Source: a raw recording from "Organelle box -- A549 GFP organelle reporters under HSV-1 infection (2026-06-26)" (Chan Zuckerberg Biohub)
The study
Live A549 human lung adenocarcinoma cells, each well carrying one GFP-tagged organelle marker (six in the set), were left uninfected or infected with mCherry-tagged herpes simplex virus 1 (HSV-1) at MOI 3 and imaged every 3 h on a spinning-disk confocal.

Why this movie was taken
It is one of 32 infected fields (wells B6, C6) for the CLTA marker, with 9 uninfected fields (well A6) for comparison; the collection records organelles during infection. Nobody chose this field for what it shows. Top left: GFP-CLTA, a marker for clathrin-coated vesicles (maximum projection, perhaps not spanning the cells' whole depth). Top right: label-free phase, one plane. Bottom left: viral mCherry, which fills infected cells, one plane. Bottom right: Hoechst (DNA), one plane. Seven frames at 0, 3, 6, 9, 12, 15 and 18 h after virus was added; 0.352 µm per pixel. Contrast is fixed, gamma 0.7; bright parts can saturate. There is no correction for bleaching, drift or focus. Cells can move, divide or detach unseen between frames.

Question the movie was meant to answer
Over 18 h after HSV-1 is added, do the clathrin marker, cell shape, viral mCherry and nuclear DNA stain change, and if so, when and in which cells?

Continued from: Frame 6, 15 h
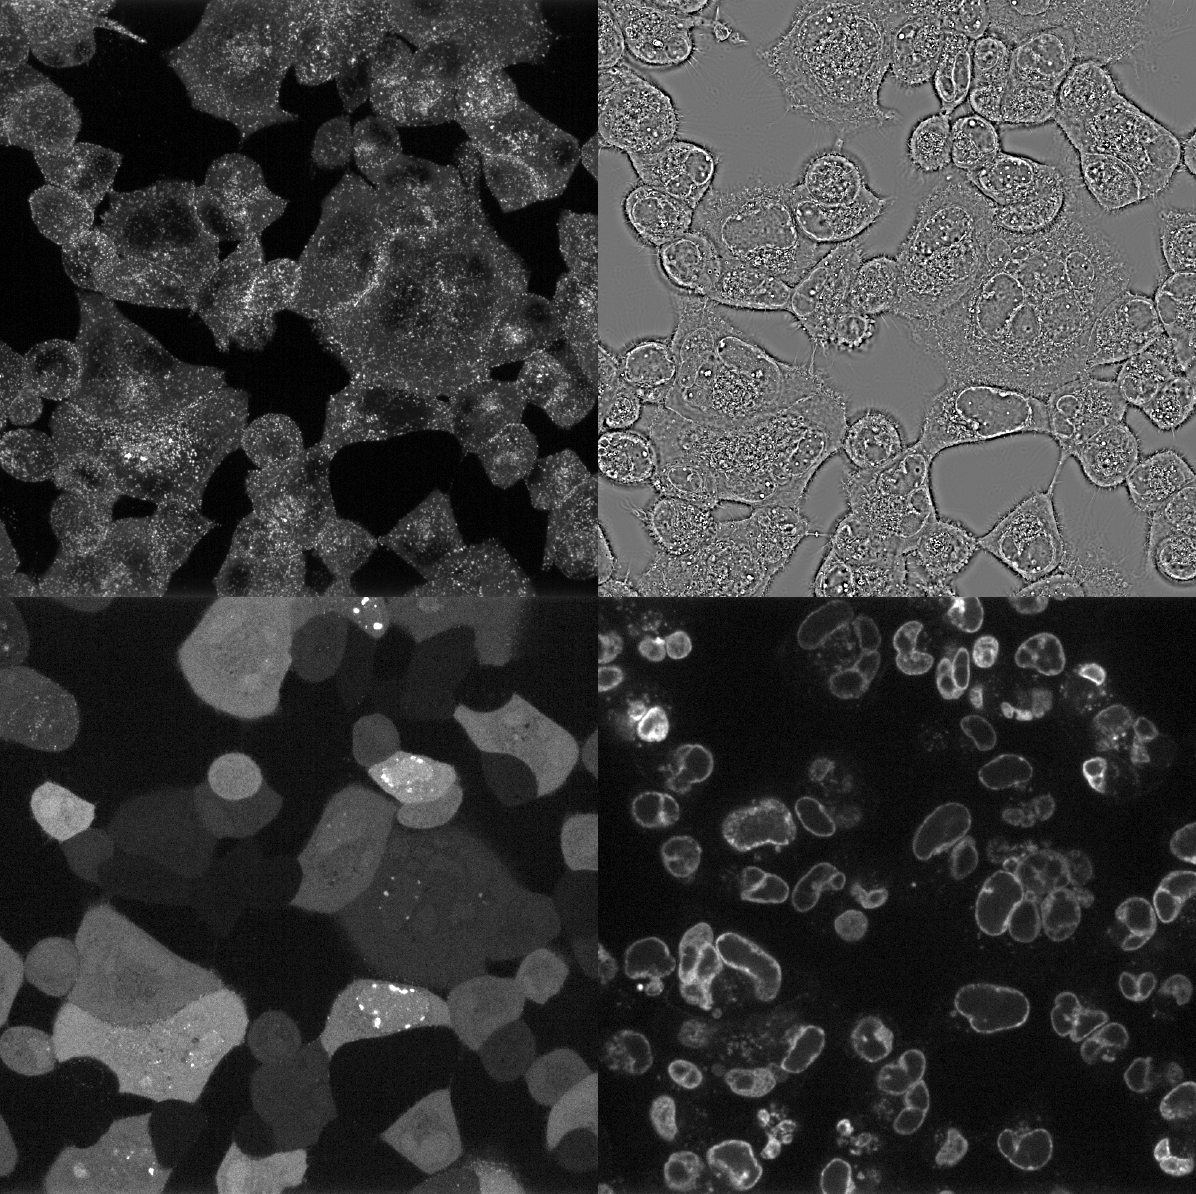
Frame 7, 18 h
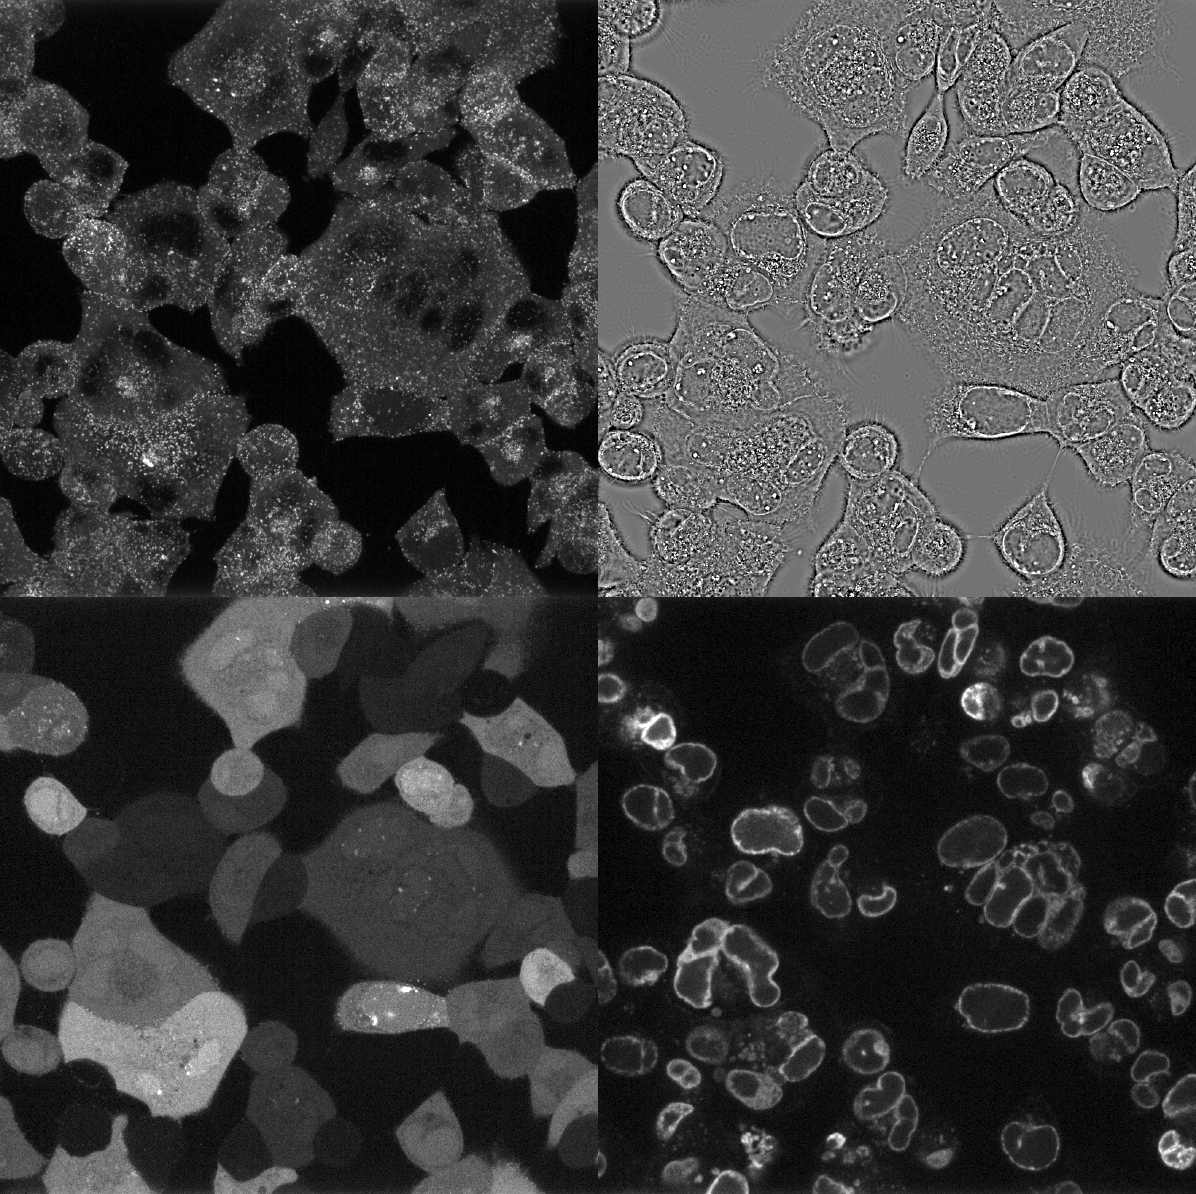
The central multinucleate area has probably fused with its mCherry-brighter neighbour. The sharp step between them is gone, and the neighbour's large nucleus now lies beside the existing nuclear cluster in one uniform expanse. Its mCherry is brighter than the central area was and about a quarter to a third below the neighbour's earlier level, close to what mixing the two cytoplasms by area would give; dilution therefore explains the fall better than a coincidental match. The line of GFP-CLTA puncta along their contact also disappeared, as expected if that membrane border was dismantled. Fusion, probably driven by viral glycoproteins, remains local: the lower-left pair keeps its step.

Elsewhere infection continues out of step, and a small cell at right brightens sharply. Every measurable nucleus now lies in mCherry-positive cytoplasm, and over 60% are hollow with thin Hoechst rims. The lower central cell retracts its extensions into a narrower block, with fewer large mCherry bodies in this plane; the bright cell above the fused area has lost its distinct bodies, through dispersal or a change of plane.

Clathrin puncta persist at the same density, but GFP-CLTA within cells is about a fifth dimmer than at 0 h, unlike in uninfected fields, so some marker may be lost. The fused cell has scattered puncta around clear nuclear shadows, while the lower-left pair keeps dense clusters.

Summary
A549 cells began as a nearly confluent sheet with clathrin in scattered vesicles and clusters beside nuclei, probably Golgi and recycling endosomes. HSV-1 is known to replicate in the nucleus and use host membranes for assembly and exit. Viral mCherry was undetectable at 0 and 3 h, weak in a few cells at 6 h, present in about 25 at 9 h, in most by 12 h and in nearly all by 15 h, always unevenly. Cell-free space rose from about 1% of the field at 0–3 h to 6% at 6 h, 23% at 9 h and about 27% thereafter. Chromatin became a thin rim around hollow nuclei, rarely at 6 h, in nearly half of measurable mCherry-positive nuclei at 9 h and over 60% at 18 h, as expected from growing replication compartments (PMC6832731). Clathrin puncta kept their density, and clusters persisted in many cells but dispersed in a central multinucleate area. Between 15 and 18 h that area probably absorbed its neighbour by fusion. Many cells remained attached at 18 h.

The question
Largely answered for mCherry, shape and DNA. mCherry rises from 6 h, unevenly, and reaches nearly all cells by 15 h. Hollow nuclei pair with mCherry (11 of 24 measurable positive nuclei at 9 h, 2 of 34 negative) and are almost absent from three uninfected fields. Cell shape changes most at 6–9 h, before many cells show mCherry; uninfected fields instead close their gaps and stay flat, and in an infected field of another well both contraction and mCherry came later, so infection is the likely cause. The uninfected fields began less crowded, so the match is imperfect. GFP-CLTA changes least: puncta and clusters per cell area stay roughly constant, while in-cell signal falls by about a fifth, which uninfected fields do not show; loss of marker or thickness beyond the projection could explain it.

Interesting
1. The central multinucleate area probably fused with its neighbour: the mCherry step and clathrin line at 15 h are gone at 18 h, the nuclei share one uniform expanse, and its mCherry level fits mixing of the two. This could be local, glycoprotein-driven fusion. Fairly sure. The lower-left pair only matched in mCherry at 12 h, keeping its clathrin-lined border. Test with membrane dye, faster imaging and fusion-blocking antibodies or glycoprotein mutants.

2. Chromatin displacement scales weakly, if at all, with mCherry. A dim cell at lower left has hollow nuclei at 9 h, and the central dim area has many at 15 h. Replication may advance separately from reporter accumulation, or fluorescence may lag. The mismatch is clear, its cause uncertain. Test by tracking cells with a replication-compartment marker (ICP8) and a polymerase inhibitor.

3. A few cells form large mCherry bodies, preceded by fine puncta in two (9–12 and 12–15 h); in the lower central cell they mostly line the nuclear edge at 15 h. They may be assembly sites or protein aggregates. Sequence moderately sure, identity unknown. Test with capsid staining, z-stacks and correlative electron microscopy.

